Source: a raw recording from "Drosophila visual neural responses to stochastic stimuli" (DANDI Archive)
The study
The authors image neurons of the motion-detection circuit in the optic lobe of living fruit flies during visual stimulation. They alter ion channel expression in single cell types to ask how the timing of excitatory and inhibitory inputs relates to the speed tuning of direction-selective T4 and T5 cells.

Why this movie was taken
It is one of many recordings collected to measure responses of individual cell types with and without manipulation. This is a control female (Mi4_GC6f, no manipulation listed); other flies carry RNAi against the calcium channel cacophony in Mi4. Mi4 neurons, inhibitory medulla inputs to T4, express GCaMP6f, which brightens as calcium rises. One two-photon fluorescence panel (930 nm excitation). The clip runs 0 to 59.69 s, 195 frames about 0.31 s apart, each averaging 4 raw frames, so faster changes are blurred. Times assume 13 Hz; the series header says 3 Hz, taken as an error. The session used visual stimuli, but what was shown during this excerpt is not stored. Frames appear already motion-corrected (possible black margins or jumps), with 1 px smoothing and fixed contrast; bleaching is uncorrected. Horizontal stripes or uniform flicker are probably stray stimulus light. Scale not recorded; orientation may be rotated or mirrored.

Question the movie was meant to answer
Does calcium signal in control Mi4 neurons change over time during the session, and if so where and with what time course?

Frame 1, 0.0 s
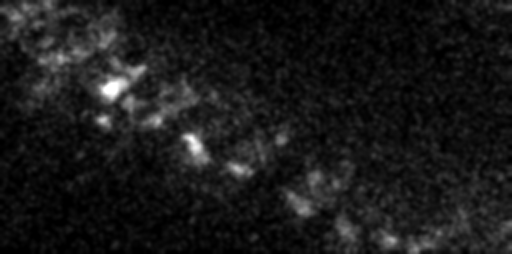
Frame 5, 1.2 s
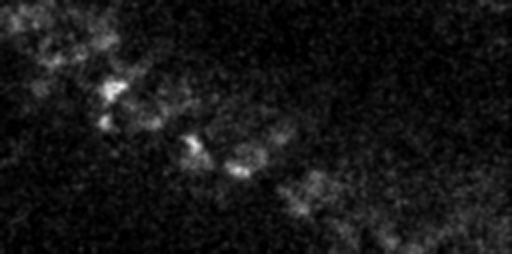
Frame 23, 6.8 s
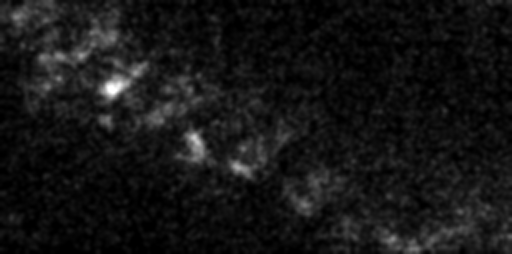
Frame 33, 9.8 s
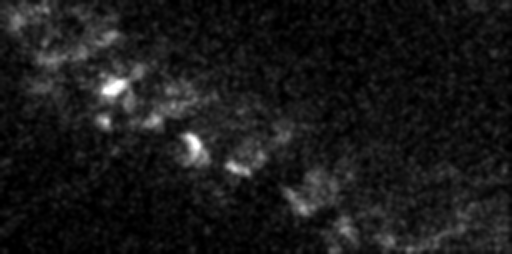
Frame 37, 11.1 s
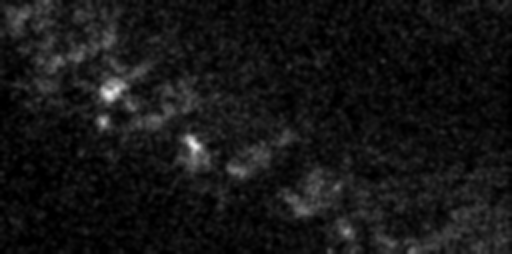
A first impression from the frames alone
Shared GCaMP6f rises recur about every 32 frames, and the signal at the very first frame has the phase of this series. Band-wide gains are seen at frames 33, 65, 97, 131, 163 and, just starting, 195, so the spacings are 32, 32, 34, 32 and 32 frames. Counting back 32 frames from the first gives frame 1, where much of the band is already high and falls over the next second. The opening decline is therefore probably the tail of another event in the series. Such regularity suggests a timed external input more than spontaneous activity. If the input is a nominal 10 s stimulus cycle, the spacing supports the assumed rate near 13 Hz over the 3 Hz in the header. The visual origin is inferred, because no stimulus record is available.

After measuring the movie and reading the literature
Brain glow pulses follow a hidden 10-second stimulus clock
In one fly, visual neurons brighten together about every ten seconds just as faint stray light in the dark part of the picture starts to flicker, so the rhythm most likely comes from the visual display; only one of five other flies clearly shows the same locking.

Three decisive tests cannot be run here: stimulus timestamps, a calcium-insensitive marker and the rest of the session are all missing. The visual cause and the calcium origin are therefore inferred. What can be tested is whether the rhythm is real and whether it follows something outside the neurons. 

It is real in this movie. The pooled band repeats at 32-33 frames and at two and three cycles, better than autocorrelated noise (p=0.008). All five complete named events show a rise in all eight regions measured, and the clip ends as another starts. The first frame is high in all eight regions and falls, as the reader argued. The reader missed an equally large event at frames 89-91 that is off the beat. It nearly cancels the measured rise in one of five cycles. 

The picture carries a substitute for the missing stimulus log. Background flicker and stripes alternate between strong and weak, about 16 frames each, with a period of 32.7 frames. Corners far from the bright tissue give the same onsets: 31.0, 63.8, 96.5, 129.2, 162.0 and 194.8. All six fall within about two frames of the reader's events. With the phase fixed by this clock, the band rises by 0.23, then loses 0.18 while stripes continue, in six of six cycles. 

I infer about 5 s of stochastic flicker alternating with 5 s of steady screen. Stray light in the band is not the cause: the rise survives local row-by-row subtraction. Lateral motion is unrelated. Focus change remains open: relative fine contrast falls slightly at the rises, a measure confounded by brightness, while the spatial pattern is unchanged. 

Processing could contribute little. One-pixel smoothing and fixed contrast cannot make a 32-frame rhythm; four-frame averaging blurs onset by about 0.3 s and could alias fast flicker, but the stripes within frames keep the same block cycle. The excerpt holds only six cycles, and it opens after an onset, which explains frame 1. 

Other flies limit the claim. The stray-light clock appears in four of five, but only one of those four shows clear band locking (2186 RNAi, six of six cycles). Three do not reach significance, and movie 310 is spoiled by jumps. None of the four repeats the decay. Receptive-field position, layer or movement might explain this; none was tested, and genotypes cannot be compared. 

The source paper could not be opened. The nearest paper opened, PMC11450186, uses noise after a uniform screen, in Tm neurons. The result is mainly ordinary: a visual neuron responding to block-wise stimulation. What is left as new is one movie's decaying Mi4 onset response. The practical gain is that stray light can recover lost stimulus timing.

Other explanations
1. Stray light added to band pixels. For: same clock; fast background and band flicker correlate 0.54 at lag 0. Against: background on/off change is 7% of the band's; the rise is unchanged (+0.23) after row-wise subtraction. About 3%. 
2. Stimulus-evoked movement changing focus. For: relative fine contrast falls at the rises (-0.014 of 0.213, p<0.001), though noise forms a smaller share of brighter frames, so the measure is confounded (r=-0.75 with brightness); similarity to the mean frame correlates 0.67 with brightness, equally confounded. Against: no lateral-shift relation; smoothed spatial pattern unchanged (p=0.26); every band pixel rises. About 15%, untested without a reference channel. 
3. Spontaneous shared activity, periodic by chance. For: the frame-90 event; 3 of 4 other movies with a clock show no significant locking. Against: phase fixed from background alone, p<0.001, circular-shift p=0.005. About 5% for the series. 
4. Motion-correction or splicing rhythm. Against: displacement uncorrelated, no duplicates. Under 2%.

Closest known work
Nearest opened: PMC11450186 (passages read). Same: noise preceded by 4 s of full-field intermediate brightness, and periodic 5 s flashes, in fly visual imaging. Differs: luminance gain control in Tm neurons; no passage found on Mi4. 
PMC13211874 (passages read). Same: two-photon calcium imaging with ternary noise, baseline from gray. Differs: Mi1, C2/C3, T4/T5, not Mi4. 
PMC8371135 (passages read). Same: white-noise imaging of motion-circuit inputs; mentions Mi4. Differs: records Tm cells and CT1. 
PMC9474608 (source): not opened. 
PMC7003801 (Matulis et al. 2020, temporal contrast adaptation in direction-selective circuits): not opened, seen as a reference; by title the most relevant, Mi4 content unchecked. 
Left as new relative to what was opened: only the decaying Mi4 onset response, in one movie.

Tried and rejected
Shared stimulus phase counted from raw frame 1: groups gave different best periods (130.2 and 132.6 raw frames), so not shown. 
Reading Mi4 ON polarity from stray-light flicker: lag-0 contamination and inconsistent later lags. 
Control versus RNAi: one locked movie of each, so nothing can be said. 
Movie 310's fitted clock (29.85 frames, r=0.44): rejected because of jumps. 
Sharpness as a focus test: confounded by brightness. In 2186 RNAi the pattern correlation also changes at onset (-0.013, p=0.007) and sharpness falls, so movement or uneven activation is possible there.

